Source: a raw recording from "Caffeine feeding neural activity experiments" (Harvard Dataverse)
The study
Five starved, tethered female Drosophila were imaged in 4-min trials before, during and after drinking sucrose alone (one fly) or sucrose with 8 mg/ml (one) or 40 mg/ml caffeine (three), to follow neural activity and behaviour around feeding. Controls are pre-feeding trials and the sucrose-only fly; trials of one fly are repeated measures.

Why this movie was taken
It is a post-feeding trial of the 8 mg/ml caffeine + 8 mg/ml sucrose fly, on an air-supported ball, starting 9.8 min after its feeding trial began. Top left: two-photon cross-section of the cervical connective (axons between brain and nerve cord appear as ellipses; paired giant fibres lie at the dorsal midline), dorsal up (inferred), with pan-neuronal GCaMP6f (green, calcium) and tdTomato (magenta, anatomy), not motion-corrected; 0.48 µm/px across. Top right: motion-corrected GCaMP dF/F, black 0 or less, blue 40%, red 100%, orange 200%, yellow 300%, white 400% or more; F0 comes from this trial's dim frames, and residual motion can mimic signal, mainly at edges. Bottom: synchronised side view, head right, scale unknown. 243 frames, 0.986 s each (0-239.5 s), each averaging 16 scans; the 80 fps side video is averaged likewise, so movement blurs and steps are unresolved.

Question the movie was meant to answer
About 10 min after low-dose caffeine feeding, does calcium in connective axons change over the trial, where and when, and does any change accompany visible behaviour?

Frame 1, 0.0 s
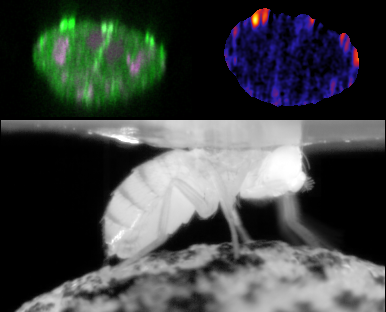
The cervical connective is the fly's neck cable: descending axons carry commands from brain to nerve cord, while ascending axons return information about limb and body state. Cut across, it shows each large axon as an ellipse and fine axons as a blurred mass. GCaMP6f reports the calcium that enters axons when they fire, smoothed over a second or more, and tdTomato shows anatomy. In other animals caffeine blocks adenosine receptors and, at high doses, releases calcium from internal stores; in flies its targets are less settled. This trial asks whether axons change calcium about ten minutes after a low dose, and whether behaviour changes with them.

At the start, most of the connective is quiet, with dF/F near zero to 40%. The paired giant fibres, the large dim profiles beside the dorsal midline, show no raised calcium, as expected for escape neurons at rest. A few axon clusters along the dorsal and lateral rim are already active, reaching 100–300% on one dorsolateral side; these are also bright in raw GCaMP, so edge motion alone probably does not explain them. The fly stands with middle and hind legs planted while its forelegs blur, so it is moving them, perhaps grooming, rather than clearly walking. One frame cannot link the two.

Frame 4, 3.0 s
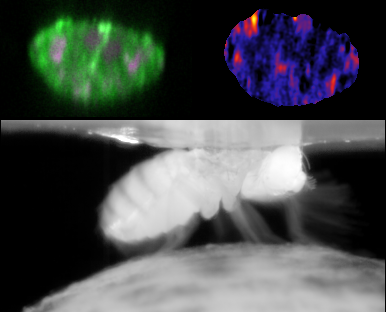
The fly breaks from standing into vigorous whole-body movement, and calcium then rises in scattered axons. By 1.0 s all the visible legs and the ball's surface are blurred, so the legs are driving the ball, probably in walking or struggling. By 3.0 s the abdomen has lifted clear of the ball and a foreleg sweeps ahead of the head.

The connective stays mostly quiet at 1.0 s. At 2.0 s a group of axons at its centre reaches about 180%, with lateral and ventrolateral foci at about 130–150%; the central one also brightens in raw GCaMP, then falls to about 100% by 3.0 s as the dorsal midline cluster rises modestly. The strongest response is dorsolateral: an axon cluster active from the start dips to about 185% at 1.0 s, then climbs to about 400% with the drive. The giant fibres remain dim, giving no sign of an escape command. Calcium following movement would fit ascending feedback from the limbs, but descending drive with slow calcium build-up is equally possible at this sampling. Dark patches beside some foci suggest that residual neck motion contributes, most of all at the rim. Nothing here yet implicates caffeine.

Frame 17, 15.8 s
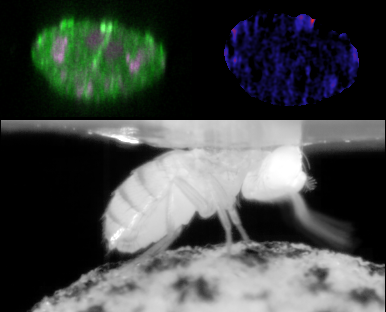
The fly alternates between driving the ball and sweeping its forelegs, and separate axon groups follow the two. It drives the ball at 7.9–8.9 s and again at 12.9–13.9 s, with the abdomen curled and the foreleg bent beneath the head. At 4.9, 10.9 and 15.8 s a foreleg sweeps ahead of the head, with the middle legs planted, probably in grooming or reaching.

The central axons reach about 160% at 7.9 s and 130% at 12.9 s, with lateral and ventrolateral foci, and are quiet by 15.8 s. Their return at the same sites suggests repeated recruitment of the same axons. Ball motion alone is not sufficient: at 4.0, 6.9 and 9.9 s the ball is still moving but the centre is below about 60%. The position or action of the forelegs may matter. While they sweep at 10.9 s, two ventral foci instead reach about 80%.

The dorsolateral cluster flares again to about 275% at 7.9 s and 185% at 12.9 s, so it is recruited in drives too, then drops to tens of percent by 15.8 s. That side stays bright in raw GCaMP, so my earlier use of raw brightness as evidence against edge motion was too strong. The giant fibres stay dim. One trial's fluctuations cannot be assigned to caffeine.

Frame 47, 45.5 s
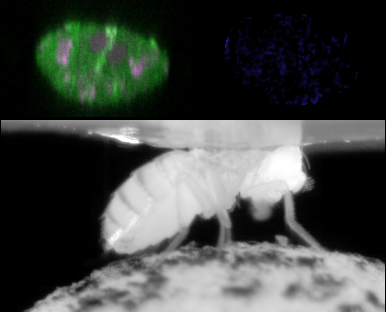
The central axons are recruited again when the fly drives the ball, then fall quiet when it stops, which strengthens their link to locomotor bouts. They reach about 135% at 20.8 s, with the ball strongly blurred, and about 115% at 35.6 s, when legs and ball shift less. A ventrolateral focus reappears with them both times. The dorsolateral cluster adds about 280% at 20.8 s but almost nothing at 35.6 s, so it serves only some drives.

Foreleg sweeping with the other legs planted recruits other axons. From 23.8 to 25.7 s the forelegs sweep at head height while the proboscis, the blunt structure below the head, is extended, and two ventral foci reach about 120% with a dorsolateral focus near 150–175%. Lower sweeping at 40.6 s brings only a dorsolateral pair. The first pattern suggests head grooming or proboscis movement. Extension could also displace the connective, but the ventral signal outlasts its shifts, so displacement is probably not the whole cause.

Near-zero dF/F at 30.7 and 45.5 s, with the forelegs planted and the proboscis held out, shows that calcium returns to baseline between bouts and that a held-out proboscis does not recruit the ventral axons. The giant fibres stay dim, and nothing suggests a sustained caffeine-driven rise.

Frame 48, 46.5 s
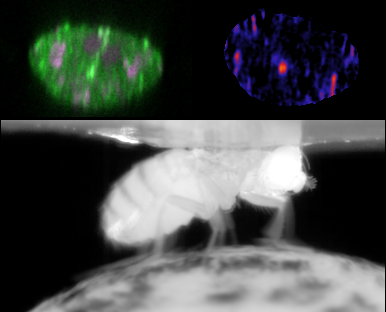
The fly switches from standing to driving the ball within one frame, and the central axons are recruited in that same second. All visible legs and the ball surface blur, the abdomen lifts slightly, and the proboscis is no longer visible below the head, so it has probably retracted. From near-zero dF/F, the central site reaches about 150–200%, with about 100–150% at the ventrolateral focus and weaker dorsolateral and lateral foci.

This is the clearest rest-to-movement pairing so far, and it supports a locomotor role over a proboscis-related one. GCaMP6f can rise this quickly, but one-second averaging hides whether calcium leads or follows the legs, so command and feedback both remain possible. The whole connective also shifts sideways by several micrometres. The central site lies far from the edge and brightens in raw GCaMP, making real calcium likely there; the rim foci are less secure. The giant fibres stay dim, so this start shows no sign of escape drive.

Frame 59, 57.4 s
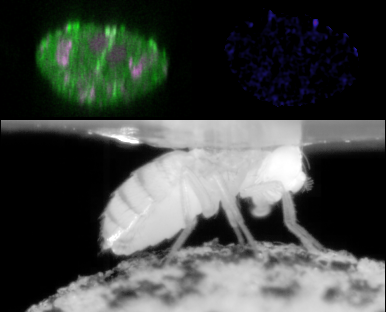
The fly stops driving the ball and spends about seven seconds sweeping or rubbing its forelegs ahead of the head, probably grooming, while its middle and hind legs stay planted. The central axons fall from about 150% through 100% to near baseline by 48.5 s and stay quiet throughout, so even sustained foreleg movement does not recruit them. That decay within two seconds suggests their firing ended with the locomotor bout.

A different, weaker pattern accompanies the sweeping: scattered lateral, dorsolateral and ventral axons reach mostly tens of percent from 50.5 to 55.4 s, with a ventral focus near 100% at 52.5 s, when a foreleg sweeps up to head height, and about 60% a second later. These could carry grooming commands or foreleg feedback, but a posture-dependent shift of the connective could also contribute.

By 57.4 s the forelegs are planted, the proboscis is probably extended again and dF/F is near zero. Ventral signal thus appears without visible extension and is absent while the proboscis is held out, which points to head-directed sweeping rather than extension as its main companion. The giant fibres stay dim.

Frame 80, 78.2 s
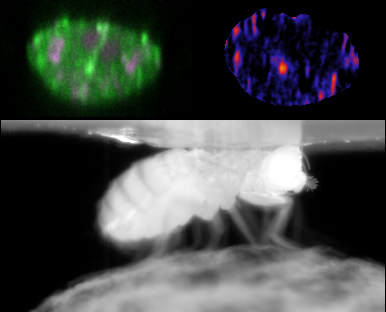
The fly goes from rest to driving the ball, then to foreleg sweeping, and then drives the ball again, and the central axons follow the locomotor bouts. They stay near baseline while it stands with its proboscis probably extended, through 61.4 s. They reach about 100% at 64.3 s as all visible legs blur, and about 200% at 78.2 s with renewed driving. Ventrolateral and lateral foci join both times, more strongly in the second bout, which could reflect more vigorous stepping or a later point in the calcium build-up.

Between bouts, foreleg sweeping leaves the central site quiet. The dorsal midline cluster instead rises by tens of percent at 67.3 and 71.3 s, as it did during sweeping at 3.0 s, but has largely faded by 75.2 s. It may carry a foreleg-related signal, though its edge position makes motion a rival explanation.

The connective shifts again at 78.2 s, so rim signals remain insecure. The giant fibres stay dim, and this intermittent activity still argues against a sustained calcium rise.

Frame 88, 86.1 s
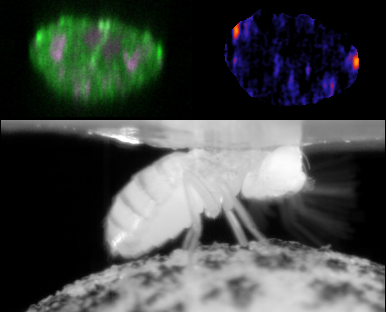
The fly switches between driving the ball and sweeping its forelegs, and each behaviour again comes with different axons. The central axons stay near 200% through 79.2 s, fall near baseline by 81.2 s and return to about 150–200% at 83.1 s as the legs and ball blur again, joined by the ventrolateral focus. At 82.1 s some leg and ball movement leaves them quiet, so they probably need more vigorous or particular stepping.

Once the middle and hind legs are planted at 85.1–86.1 s, the forelegs sweep widely, probably in grooming, and the central site fades. One dorsolateral and one opposite lateral rim focus instead strengthen to about 200%. Because the connective is tilted, these could be a left-right pair carrying grooming commands or foreleg feedback. A simple sideways shift should not brighten both edges, which favours real calcium, although deformation or motion along the neck remains possible. The giant fibres stay dim.

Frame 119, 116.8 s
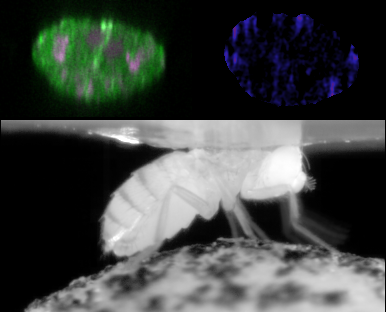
The fly grooms, stands and drives the ball by turns, and different axons accompany each. From 87.1 to 89.1 s its forelegs sweep, at first at head height, while the proboscis is extended, and a ventral focus climbs to about 190% at 88.1 s, the strongest ventral signal so far. The dorsolateral and opposite lateral rim axons peak with it at 200–250%. In other flies, lateral and medial-ventral pairs of descending axons encode head grooming (PMC9605690), so these may be grooming commands; foreleg feedback or proboscis control remains possible. The ventral signal stays high while the connective shifts by about 2 µm between frames, so displacement alone is an unlikely cause.

The central and ventrolateral axons return with each drive: about 155% at the centre at 92.0 s, 145% at 100.0 s and 150% at 114.8 s. Driving and sweeping mix from 101.9 to 104.9 s, and central and rim axons are then active together. At 113.8 s a more medial dorsolateral focus reaches about 225% while the sweep-related pair stays low, so it is probably a separate axon.

Standing with the proboscis held out at 96.0–98.0 s brings near-zero dF/F, apart from weak dorsal foci, and partial foreleg movement at 116.8 s only tens of percent. The giant fibres stay dim.

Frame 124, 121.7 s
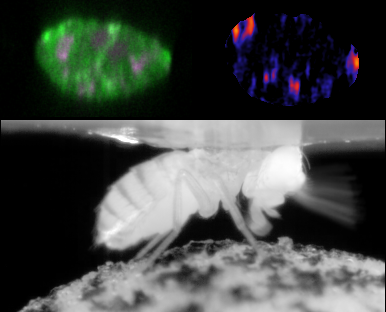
The fly drives the ball briefly at 118.8 s, then switches to wide foreleg sweeps with its middle and hind legs planted, and different axons take over in turn. From low dF/F at 117.8 s, the central and ventrolateral foci reach about 90% with the drive. They hold at about 95% at 119.8 s as the ball slows and the forelegs begin to sweep, and the centre halves by 120.7 s, as expected if slow calcium decay trails a short locomotor burst. The medial dorsolateral axon reaches about 200% with the drive.

As sweeping rises to head height, the dorsolateral and opposite lateral rim axons climb to about 200%, more locally. This gradual rise fits sustained grooming commands or foreleg feedback.

At 121.7 s two ventral foci reach about 100–120% as the proboscis is clearly extended, with ventral brightening in raw GCaMP. Ventral, rim and proboscis events coincide again, as at 87.1–89.1 s, so the fly may be grooming its head or proboscis. Extension while standing left the ventral sites quiet, so the sweeping probably matters. The connective also moves back by about 2 µm then, so displacement may add to the signal. The giant fibres stay dim.

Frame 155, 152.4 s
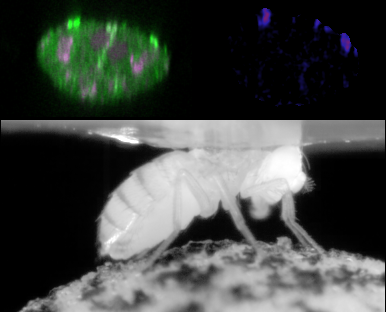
The fly ends its grooming-like bout and settles into standing, and most of its axons return to baseline. The ventral foci stay at about 100–140% at 122.7 s, fall to about 30% at 124.7 s as the forelegs drop lower and the proboscis is withdrawn, then return to about 100% at 126.7–127.7 s as head-height sweeping resumes and the proboscis extends again. They outlast that extension, at about 80% while sweeping continues to 129.7 s, so their activity follows the head-directed sweeps more closely than the proboscis itself. The dorsolateral and opposite rim axons run alongside at about 120–175%, and nearly all of this fades by 132.6 s as the forelegs come down.

Standing brings a different pattern: one dorsal focus near 135% at 136.6 s, then foci on both sides at about 60–100% from 145.5 to 152.4 s. The tdTomato landmarks keep their places, so these are probably different axons, perhaps carrying posture or internal-state signals; rest-encoding descending axons exist in other flies, some at the lateral extremities (PMC9605690). All vanish around 142 s, when the proboscis lengthens and moves and the raw connective also blurs, so motion may dilute small bright axons. The central axons and giant fibres stay quiet, matching the absence of walking and escape.

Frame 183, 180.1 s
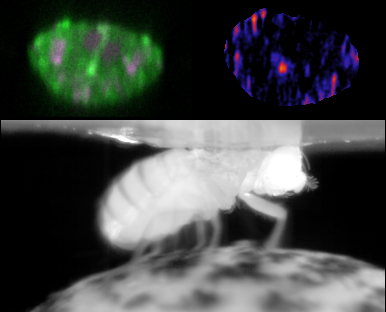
The fly moves between standing, locomotor bouts and foreleg sweeping, and its central axons again follow the bouts. They reach about 115% at 157.4 s as several legs and the ball shift, are quiet during sweeping and standing, then reach about 140% at 174.2 s and 160% at 180.1 s while the ball is driven. Ventrolateral, lateral and dorsolateral foci accompany these bouts. At 180.1 s the visible foreleg is bent and fairly sharp while the rear legs and ball blur, so vigorous foreleg movement is probably not required; whole-body drive or middle- and hind-leg feedback fits better.

Low sweeping at 161.3 s brings only tens of percent dorsolaterally and at the dorsal midline, so the strong rim pattern is not obligatory. As the sweeps rise to head height, a ventral focus climbs to about 50% at 164.3 s and 90% at 165.3 s, with no proboscis visible, and has fallen to about 30% by 166.3 s when the proboscis appears and the forelegs drop. Ventral activity thus precedes the proboscis movement here, which favours a link to head-directed sweeping.

Near-zero dF/F while standing at 171.2 s argues against a lasting rise, and the giant fibres stay dim.

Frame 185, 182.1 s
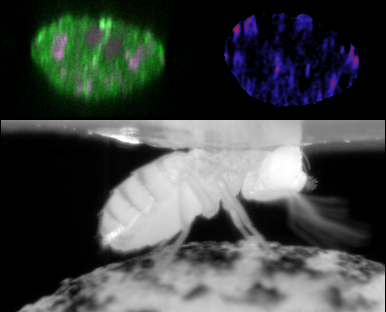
The fly ends its locomotor bout and switches to foreleg sweeping, and the central axons lose about half of their calcium within about a second of the switch. At 181.1 s all visible legs and the ball blur while the forelegs begin reaching ahead, and the central site still holds about 135–145%, down from about 160%. By 182.1 s the middle legs are planted, the ball is nearly sharp and the forelegs sweep widely, probably in grooming; the centre has dropped to about 65%. This again ties it to whole-leg drive rather than foreleg movement.

The ventrolateral focus already weakens at 181.1 s while driving continues, so it may belong to different axons with their own timing. The dorsal midline cluster rises by tens of percent as sweeping takes over, as in some earlier sweeps. Its larger raw GCaMP brightening coincides with a shift and sharpening of the connective, so motion may contribute both to this and to the steep central drop. The giant fibres stay dim.

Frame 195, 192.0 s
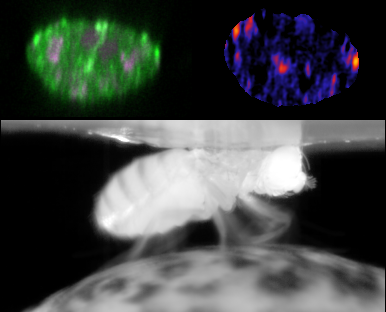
The fly alternates twice between driving the ball and foreleg sweeping, and its two main axon groups now overlap in time. The central axons reach about 100% as the legs drive the ball at 184.1–185.1 s, fall only to about 50–65% during sweeping at 187.0–189.0 s, when the ball still moves a little, and return to about 130% at 190.0 and 192.0 s. Between these last two they dip to about 80% as the forelegs sweep again. The ventrolateral focus joins both drives.

The dorsolateral and opposite lateral rim axons build to about 170–200% during sweeping, then stay high, up to about 240% on the opposite rim, as driving resumes. Some sweeping persists at 191.0 s, but by 192.0 s the forelegs are mostly bent beneath the body, so calcium may be decaying slowly or these axons may keep firing into locomotion. They stay bright although the connective shifts by 192.0 s, which makes a purely posture-dependent artefact less likely.

The dorsal midline cluster is lowest in the drive at 184.1 s, rises to about 65% in the sweep at 186.1 s and about 80% at 191.0 s, and is weaker in the drives at 190.0 and 192.0 s. This near-alternation with the central axons supports my foreleg-related reading of it. The giant fibres stay dim.

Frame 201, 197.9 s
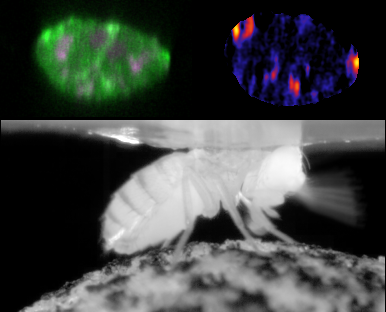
The fly winds down its locomotor bout and returns to foreleg sweeping, and the central axons quieten while a ventral group takes over. The central axons follow an uneven drive, dipping to about 80% at 193.0 s and returning to about 160% at 194.0 s. They fade as the ball slows, and the ventrolateral focus is also lost once the ball is still at 197.9 s.

The dorsolateral and opposite lateral rim axons stay near 150–300% throughout. Persistence this long suggests continued firing rather than slow decay. Foreleg sweeps at 193.0 s and from 195.0 s could sustain it.

Two ventral axon foci reach about 80% at 196.9 s as the sweeps rise to head height, and one reaches about 160% at 197.9 s with brightening in raw GCaMP. A blunt structure below the head, probably the extended proboscis, is clear only at 197.9 s. Ventral activity therefore begins before visible extension and before the connective shifts, so displacement alone is an unlikely cause. The pairing resembles 87.1 and 121.7 s, and the early start again fits a head-grooming programme that may include the proboscis. The giant fibres stay dim.

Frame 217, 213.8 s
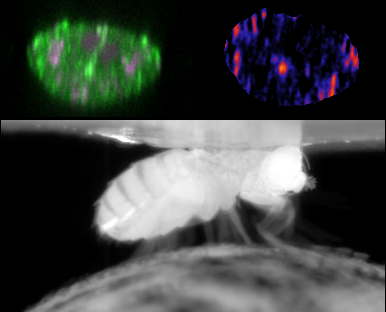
The fly settles from grooming-like sweeping into standing, then drives the ball again, and the central axons are recruited only with the drive. They stay near baseline from 200.9 to 210.8 s, then reach about 200% at 213.8 s as the legs and ball blur and the abdomen lifts. The ventrolateral focus rejoins at about 100–150%.

The dorsolateral and opposite lateral rim axons fall from 200–300% to tens of percent by 202.9 s. They stay weak during renewed foreleg sweeping at 205.9 and 208.8 s, so sweeping alone does not sustain them, contrary to my last suggestion; a particular grooming movement or preceding locomotion may matter. Their return at 213.8 s includes extra rim foci and comes with a connective shift, so motion may contribute.

The ventral foci are gone by 200.9 s and stay absent at 210.8 s, when the proboscis is probably extended, so holding it out does not recruit them. The giant fibres stay dim, and the return to baseline again argues against a sustained rise.

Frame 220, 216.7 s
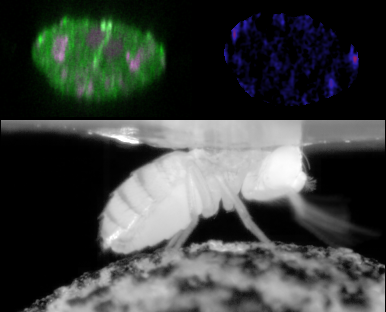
The fly ends its locomotor bout and changes to foreleg sweeping, probably grooming, and its axons go quiet in sequence. The central axons fall first, from about 200% to 100–150% at 214.8 s as the drive wanes and the forelegs begin sweeping, then to tens of percent once the middle and hind legs are planted at 215.7 s. A fall over about two seconds fits calcium clearance after locomotor firing stops.

The dorsolateral and opposite lateral rim axons instead peak near 200% at the transition, remain at about 100–150% at 215.7 s, then drop below about 100% while sweeping continues. This again argues that sweeping alone does not sustain them; they may be tied to the switch between actions or to an early grooming movement. The ventrolateral focus also outlasts the centre, unlike at 181.1 s, so its timing varies between bouts. The connective shifts as the legs plant, so motion may sharpen the declines. The giant fibres stay dim.

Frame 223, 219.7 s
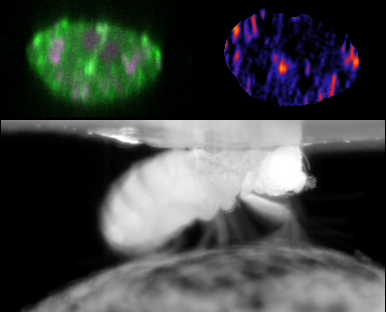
The fly lowers its forelegs, stands briefly, then drives the ball hard, and its connective goes from nearly silent to widely active within one frame. At 217.7 s the ball is still and dF/F is near zero, although the proboscis is probably extended and the forelegs are still moving slightly, again showing that neither is enough to recruit the ventral or central axons. At 218.7 s the legs and ball blur, the proboscis is no longer visible, and the central axons jump to about 200%, with the ventrolateral focus near 150%. Both hold at 219.7 s, as expected if firing continues through the drive.

The dorsolateral and opposite lateral rim axons also rise at once and reach about 200% by 219.7 s, from near baseline and with little sustained sweeping. This weakens my grooming-related reading; they may serve vigorous leg action more generally. The connective shifts as driving begins, so motion may inflate the rim foci. The giant fibres stay dim.

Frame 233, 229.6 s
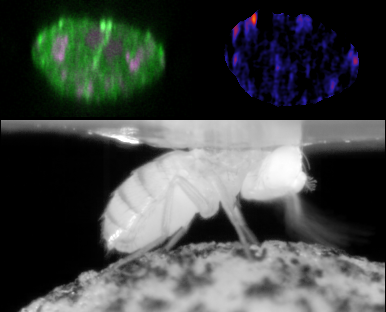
The fly moves through two full-body drives separated by mixed leg movement and a near-pause, and the central axons distinguish between these kinds of movement. From about 190% at 219.7 s they fall to about 70% at 221.7–222.7 s, although the ball still moves and the forelegs sweep. They return to about 135–150% at 226.6–227.6 s, with the visible foreleg bent beneath the head, then fall to tens of percent by 229.6 s as the middle and hind legs plant and foreleg sweeping resumes. "Locomotor" is therefore too broad a label: these axons probably carry commands or feedback for a particular vigorous whole-body drive.

The dorsal midline cluster nears 90% during the mixed movement and drops to about 40% as the second drive starts, further supporting its foreleg link. Two dorsolateral axons now separate: the more medial one climbs to about 220% with the second drive and still holds about 160% at 229.6 s, outlasting the centre, while the one paired with the opposite lateral rim falls to about 80% with its partner.

The connective shifts with these drives, so repeatable displacement may inflate the signals. The giant fibres stay dim.

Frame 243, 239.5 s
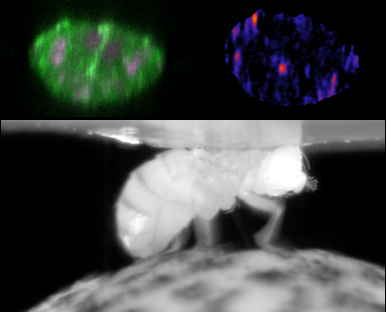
The fly drives the ball twice, separated by foreleg sweeping, and the central and ventral axons take turns. The central axons jump from tens of percent to about 140% with the drive at 232.6 s, when the medial dorsolateral axon reaches about 300%. They are quiet by 235.5 s and return to about 130% at 239.5 s with the ventrolateral focus. In that last bout the ball blurs only partly, but the abdomen curls under and the foreleg bends beneath the head, so these axons may track whole-body effort or posture rather than ball speed.

A ventral focus reaches about 90% at 236.5 s, when the proboscis is fully extended during head-height sweeps, and fades as it withdraws and the sweeps drop at 237.5 s. The dorsolateral and opposite rim axons rise with it to about 130–150%. Partial extension without such sweeps at 231.6 s leaves the ventral site quiet. This repeats the earlier pairings of head-directed sweeping with full proboscis extension, although the connective also shifts.

The giant fibres stay dim to the end. Calcium changed throughout this trial in behaviour-linked bouts, with no sustained rise; attributing any of it to caffeine requires comparison with this fly before feeding and with more sucrose-fed flies.

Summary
Descending axons in the fly's neck connective carry commands to the nerve cord, and ascending axons return body-state information. GCaMP6f reports their calcium over about a second. The fly alternated between standing, foreleg sweeping (probably grooming) and vigorous ball-driving, and different axons followed each.
- Central axons rose to about 100–190% dF/F in about two dozen peaks during drives (for example 46.5, 78.2, 180.1, 213.8 and 218.7 s), with ventrolateral and lateral foci, and mostly fell within one to three seconds. Some ball movement left them quiet (82.1 s).
- Dorsolateral and opposite lateral rim axons rose and fell together, reaching 200–300% in some longer sweeps (87–88 and 187–199 s), but also rose in drives. A more medial dorsolateral axon flared separately in some drives, to 300–400% (2.0 and 232.6 s).
- Ventral axons reached about 80–190% in head-height foreleg sweeps (23.8–25.7, 52.5, 87.1–89.1, 121.7–123.7, 126.7–129.7, 165.3, 197–199 and 236.5 s), usually with full proboscis extension.
- Standing usually brought near-zero dF/F (57.4 and 171.2 s), although dorsal foci on both sides lit at about 145–156 s.

The giant fibres stayed dim throughout, matching the absence of visible escape.

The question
Partly answered. Calcium changed repeatedly in particular axons. Central changes accompanied whole-body drive (45.5 to 46.5 s and 217.7 to 218.7 s), and ventral changes accompanied head-directed sweeping. Real calcium is likely at the centre and ventrally: GCaMP roughly doubled there while tdTomato changed by under 10%. Drives moved the connective about 3 µm, and tdTomato rose by almost half at the opposite lateral rim, so that signal is partly inflated. I saw no progressive rise and no connective-wide wave reaching the giant fibres. A steady elevation present from the start would be hidden, because F0 comes from this trial. One-second averaging leaves command and feedback unresolved. Movement-linked calcium does not require caffeine: mean dF/F was about 16% while the ball moved and 7% otherwise here, against 15% and 6% in the sucrose-only fly 41 min after feeding, and 22% and 5% in an unfed trial of another fly that moved little. Those are other flies, so a caffeine effect on size or frequency cannot be judged without this fly's own pre-feeding trials.

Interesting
1. The central axons follow vigorous drive with the abdomen tip off the ball and the forelegs bent beneath the head, rather than all ball motion; when the ball moves while the forelegs sweep ahead, they are weaker. They may carry a whole-body stepping command or leg and abdominal feedback. I am fairly confident of the association and unsure of the direction. In other flies most recorded descending axons encode walking and lie dorsally (PMC9605690), which leaves a central group's identity open. Faster imaging with leg tracking, cell-type-specific GCaMP and silencing would test it.

2. Ventral axons track head-height sweeps (correlation about 0.75) and not low sweeps or a proboscis held out while standing (210.8 and 217.7 s). They sometimes start before the proboscis appears (165.3 and 197.0 s) and survive connective shifts. In other flies, medial-ventral and lateral descending pairs encode head grooming (PMC9605690), and some ascending neurons report proboscis extension (PMC10076225). I favour head grooming with moderate confidence. Separate evoked extension and evoked grooming would test it.

3. Dorsal foci on both sides stay lit for about 13 s of quiet standing, until the next drive. They could signal rest, posture or a recent meal; a few descending axons encode rest in other flies (PMC9605690). My confidence is low, since other standing periods lack them and their loss around 142 s coincides with a blurred connective. Repeating trials in fed and starved flies, with and without caffeine, would help.

